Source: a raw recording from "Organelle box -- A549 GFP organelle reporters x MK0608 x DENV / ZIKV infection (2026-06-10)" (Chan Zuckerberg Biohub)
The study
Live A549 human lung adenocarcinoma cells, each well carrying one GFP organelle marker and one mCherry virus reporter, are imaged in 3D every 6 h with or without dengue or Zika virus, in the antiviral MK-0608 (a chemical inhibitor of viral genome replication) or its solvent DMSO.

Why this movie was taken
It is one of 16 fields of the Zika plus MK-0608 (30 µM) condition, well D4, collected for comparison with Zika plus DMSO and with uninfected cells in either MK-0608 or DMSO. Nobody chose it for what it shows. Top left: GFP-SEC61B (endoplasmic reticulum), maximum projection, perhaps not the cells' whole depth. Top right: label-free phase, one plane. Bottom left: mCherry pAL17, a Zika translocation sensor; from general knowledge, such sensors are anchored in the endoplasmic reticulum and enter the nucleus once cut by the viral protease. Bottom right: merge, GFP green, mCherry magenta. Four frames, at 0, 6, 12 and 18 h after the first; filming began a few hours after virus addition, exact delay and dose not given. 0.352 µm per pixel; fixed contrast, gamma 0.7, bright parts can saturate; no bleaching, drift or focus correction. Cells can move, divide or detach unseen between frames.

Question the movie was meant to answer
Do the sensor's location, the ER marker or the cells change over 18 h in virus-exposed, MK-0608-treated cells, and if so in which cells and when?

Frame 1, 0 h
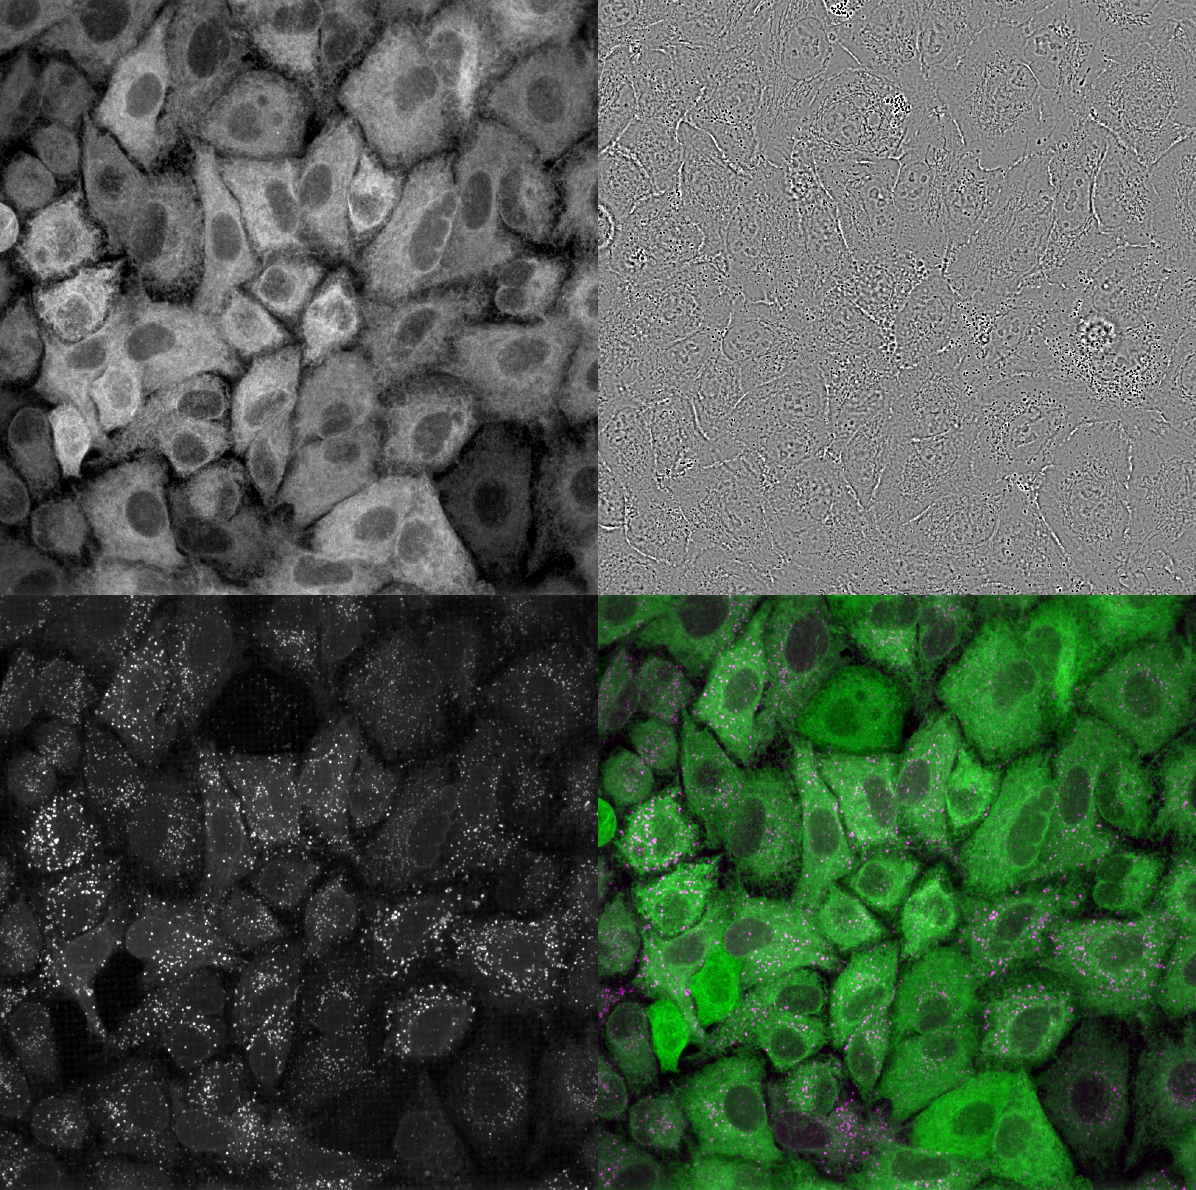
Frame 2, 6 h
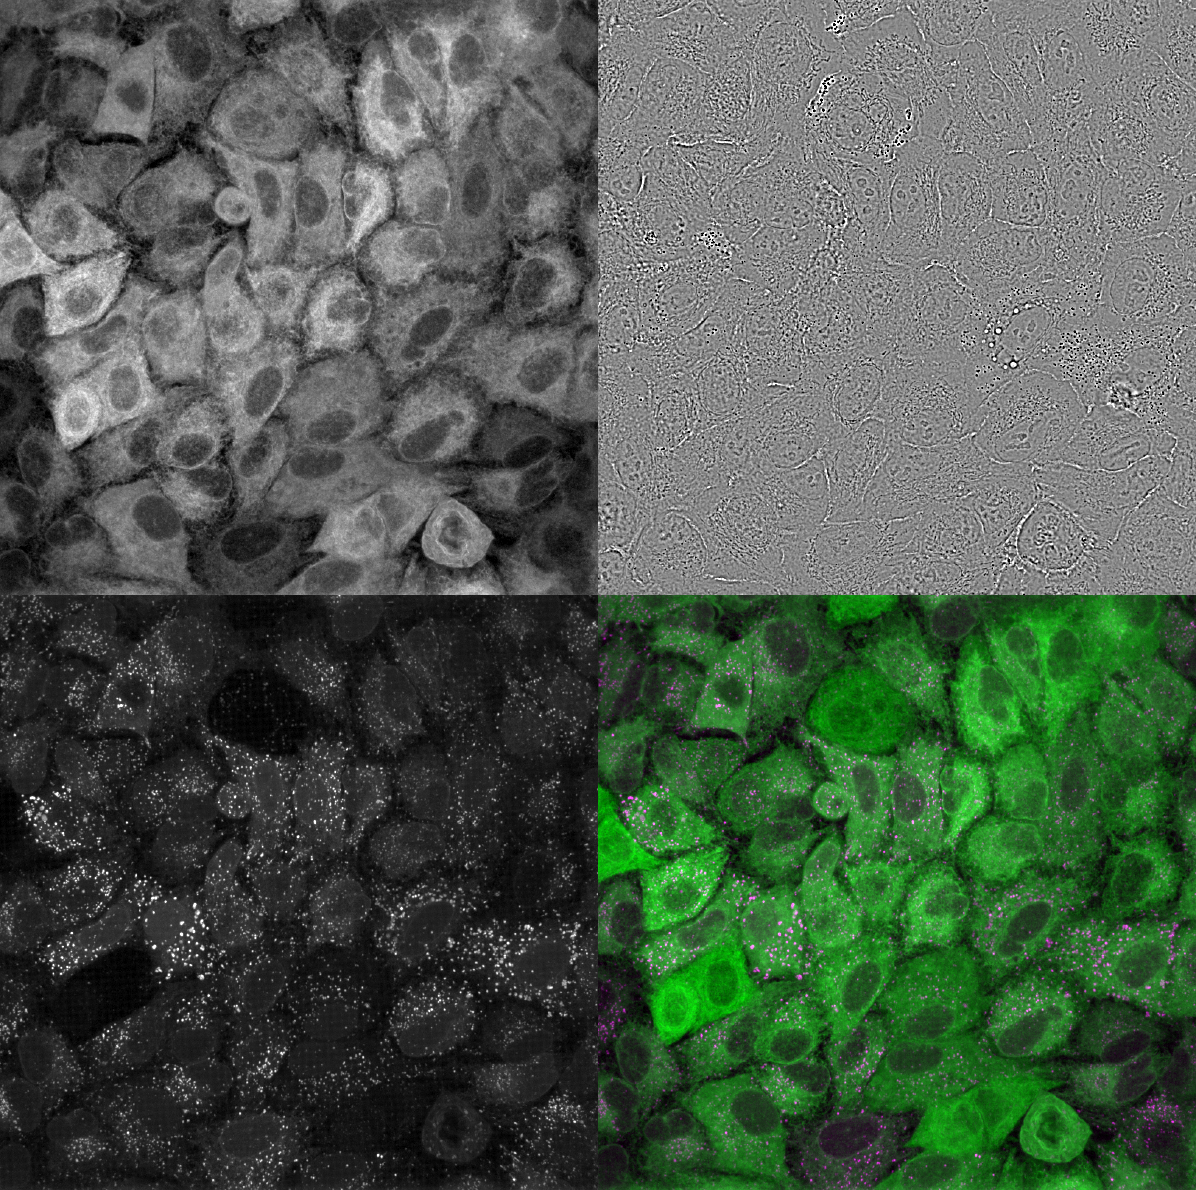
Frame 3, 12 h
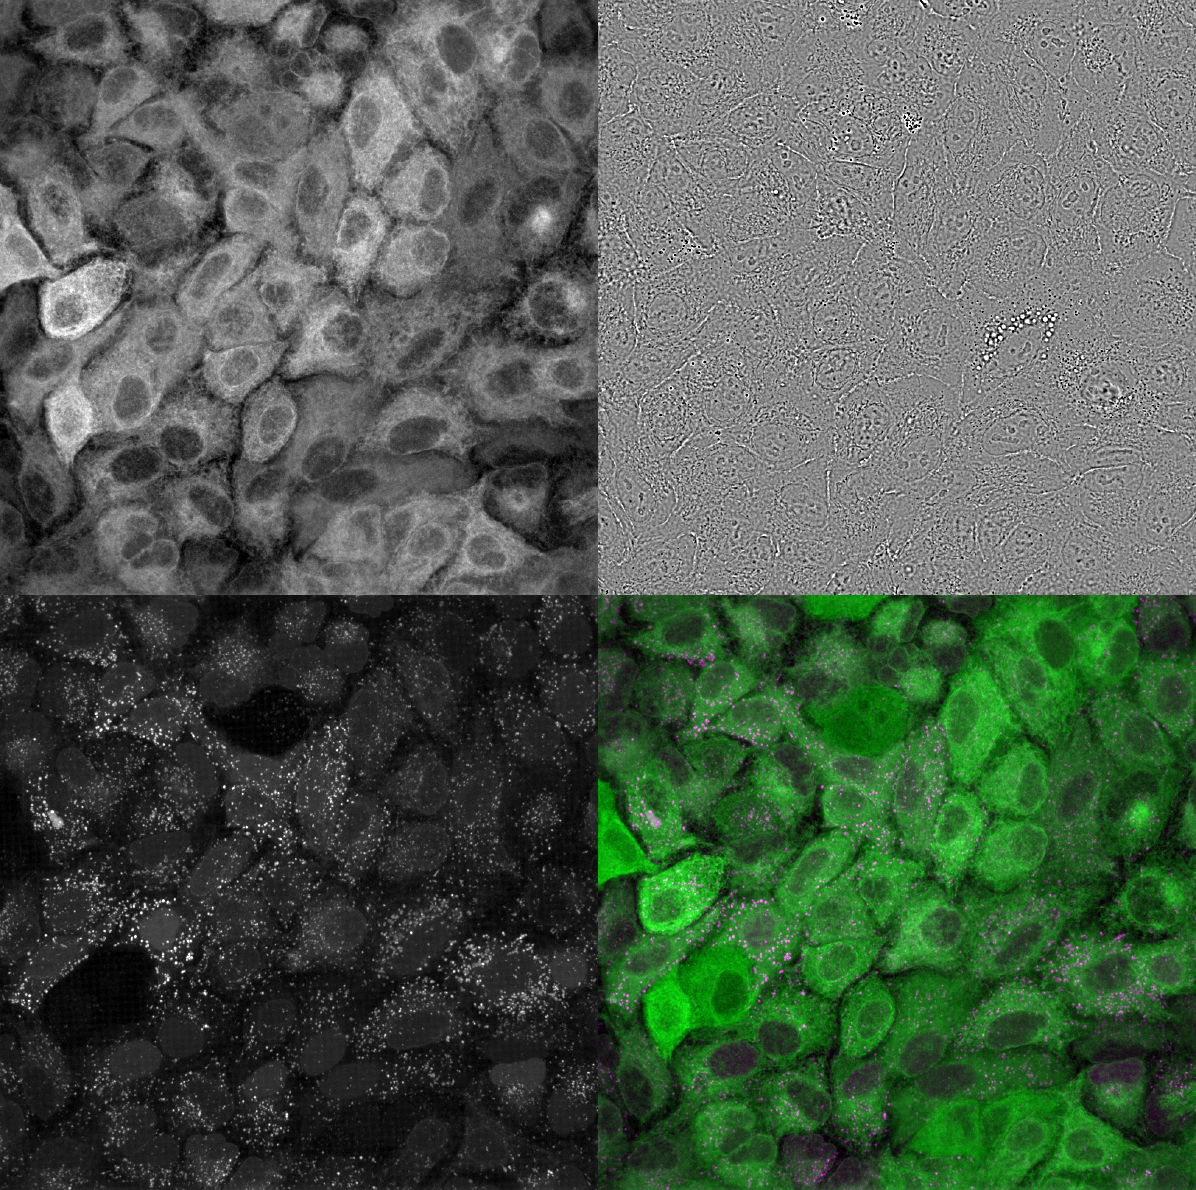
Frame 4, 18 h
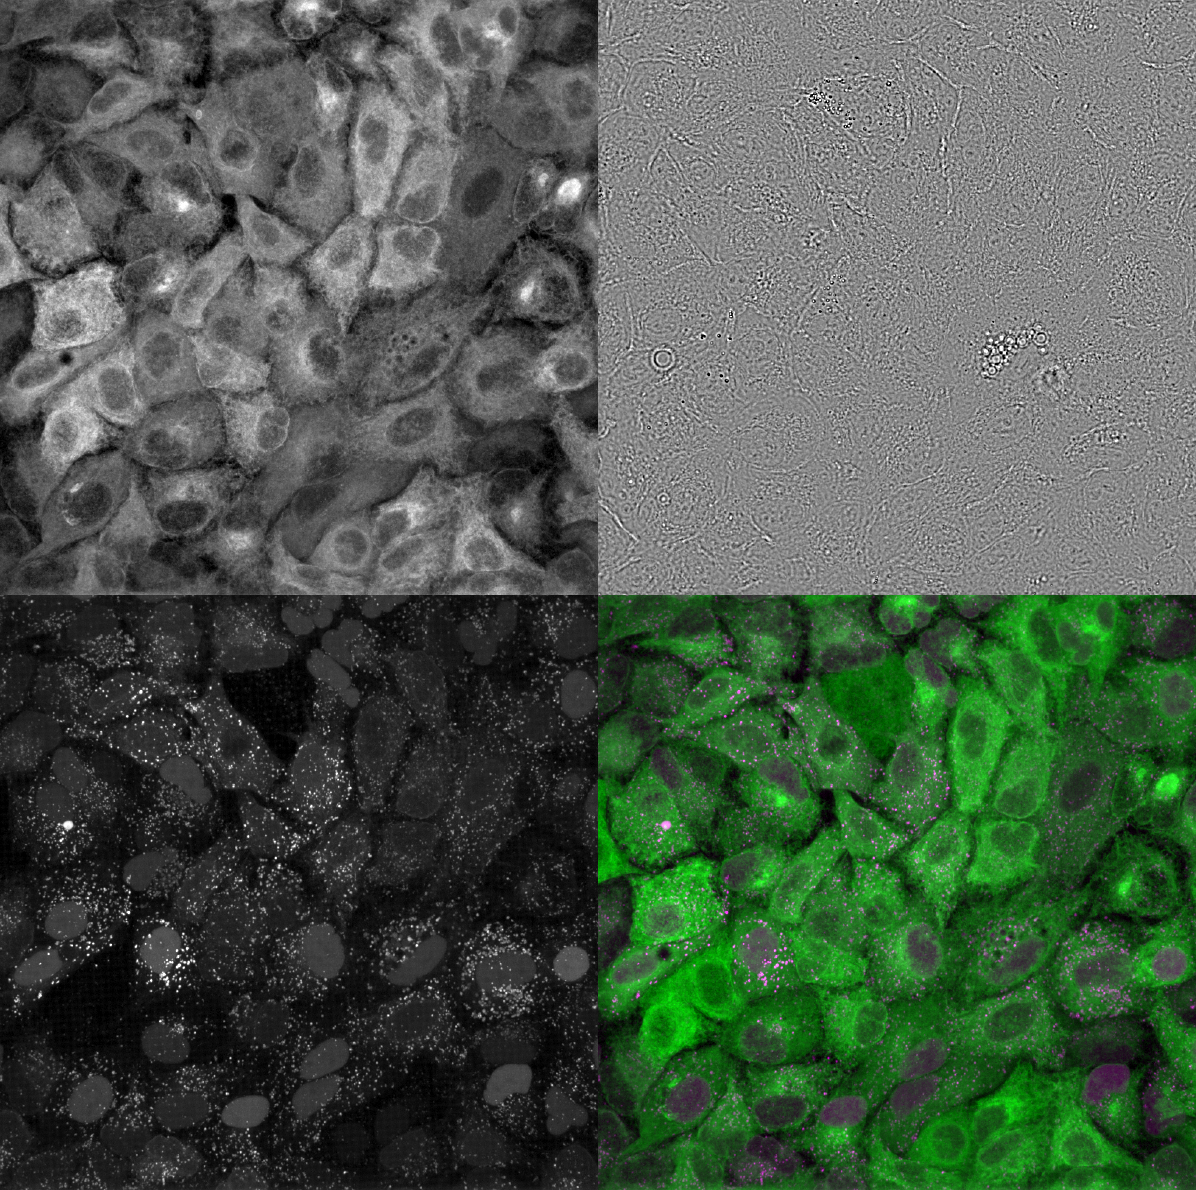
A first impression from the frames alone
Viral protease activity appears late despite MK-0608, then spreads to many more cells within one interval. Seen: no nucleus clearly stands out in sensor at 0 and 6 h, about nine do at 12 h and about 25 at 18 h. Earlier notes put vehicle-treated infected fields at about five by 6 h and about 25 by 12 h, with uninfected fields lacking the change. Established: MK-0608 should block genome copying, so abundant protease requires either replication that escapes the drug or prolonged translation of incoming RNA. Inference: the curve looks shifted later rather than capped, which fits partial inhibition, slow build-up of the active triphosphate or drug loss. Slow accumulation of protease from incoming genomes is less likely but not excluded.

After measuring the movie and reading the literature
Zika drug delays the protease signal without abolishing it
In Zika-exposed lung cells given a drug that should stop the virus copying its genome, a sensor of the viral protease still entered 47 nuclei in two fields by 18 h, later and more weakly than in two untreated infected fields, and it entered none in two uninfected fields.

The sensor should stay on the ER until the Zika protease cuts it and then fill the nucleus (general knowledge, stated in the record; same principle shown for dengue). In this drug-treated field no clear nucleus is filled at 0 or 6 h, about 10 are at 12 h and 22 at 18 h. Eight nuclei matched by position in two fields all brightened between the last two frames. The first reader's counts were sound.

The comparison fields make it virus-dependent. A second field of the same well gives 0, 0, 5, 25. Two vehicle-treated infected fields give 0, 8, 33, 35 and 0, 7, 32, 36. Two uninfected fields, one with drug, give zero in every frame. The order holds at other cut-offs, with at most one false hit per control frame. A GFP-only mask finds fewer filled nuclei and does not rank one vehicle field above this one at 18 h, because it misses lobed nuclei. Bleaching, fluorescence focus and saturation do not explain the change, and projection would affect the controls equally. By five readouts the drug-treated cells at 18 h stand where vehicle cells stood at about 8 to 10 h.

The best reading is incomplete inhibition: protease builds up late in cells infected from the start. This is inferred. No RNA was measured, no full replication block was filmed, and with one well per condition an unequal virus dose would look similar. It is unsurprising: in Vero cells the compound's EC50 against Zika is 1.3 to 20 µM and 22 µM cut viral RNA by 1.7 log10, although 11 µM almost blocked antigen. Slow accumulation from incoming genomes is less likely but not excluded, because ER clustering beside filled nuclei is barely above that of unfilled neighbours (p=0.08 and 0.05).

Two parts of the original interpretation go too far. 'Shifted rather than capped' cannot be decided: the count is still rising at the last frame, more slowly than in vehicle, and the nuclei are dimmer. 'Spreads' found no support: newly filled nuclei are no nearer to earlier ones than unfilled nuclei are (p=0.45 and 0.20).

I also asked whether the drug separates protease sensing from ER remodelling. Raw values suggest it: 20 of 47 filled nuclei with strong ER clustering against 57 of 65 in vehicle at 12 h. But at equal nuclear signal the difference was not significant (p=0.07), and correction for each field's starting level left it against only one of two vehicle fields. It stays a weak lead.

No paper accompanies the record and none was found. What is new is a single-cell time course of a drug whose partial potency is known.

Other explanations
1. Translation of incoming genomes without copying, summed over time by an accumulating sensor (about 15% as main cause). For: ER clustering near filled MK nuclei is only marginally above neighbours. Against: nothing at 0 to 6 h, then accelerating; some cells have bright ER foci. Untested: no full-block baseline.
2. Lower effective virus dose or a cell-state difference in well D4 versus C4 (about 12%). It would also delay and dim filling. One well each; not testable here.
3. Second-round spread between 12 and 18 h (about 5%). Against: no spatial clustering around earlier filled nuclei, though with 10 and 5 seeds power is low.
4. Toxicity, mitosis, imaging or projection artefact (about 3%). Against: 0 filled nuclei in uninfected+MK at all times; bleaching, fluorescence focus and saturation do not explain it.
Drug loss, slow triphosphate build-up and late addition are sub-forms of incomplete inhibition and cannot be separated without re-dosing. Addition time is not stated; in Vero cells potency was kept with addition up to about 10 h.

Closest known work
Nearest: PMC4862633 (opened, passages): the same compound (7DMA) against Zika in Vero cells; EC50 20 (CPE), 9.6 (yield), 1.3 (plaque), 5.7 µM (antigen); 1.7 log10 RNA reduction at 22 µM and 3.9 at 45 µM or more; antigen almost blocked at 11 µM; RNA production begins at 10 to 12 h; delays disease in mice. Partial potency is known; what is left is the single-cell time course of protease sensing in A549 at 30 µM.
PMC9640912 (opened, passages): ER-anchored, protease-cut nuclear reporter filmed with dengue; translocation from about 8 h, half-maximum about 14 h, none in mock. Same sensor principle; no polymerase inhibitor in the passages read.
PMC10754076 (opened, passages): Zika ER clusters converge beside the nucleus in step with viral RNA from 16 h. Same ER change; other drugs.
PMC4697809 (opening only): live-cell analysis and modelling of a dengue mutant; a lead.
PMC11271582 (opening only): a dengue NS4B inhibitor blocks replication organelle formation; different target.

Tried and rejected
A detector of bright mCherry blobs without an ER-exclusion test counted 29 to 57 objects even in controls, so it was dropped. Field-wide GFP foci counts were dominated by ordinary perinuclear ER and edges; foci near filled nuclei versus random points gave p 0.04 to 0.97, and 0.28 and 0.10 in the MK fields at 18 h. GFP-hole counting by Laplacian over-counted, about 120 per field. Nuclear solidity did not differ between MK and DMSO filled nuclei (p 0.26 to 0.86), but the cut-offs exclude the most lobed. The spread test was negative. Literature searches on input-genome translation and single-cell inhibitor timing found nothing closer.

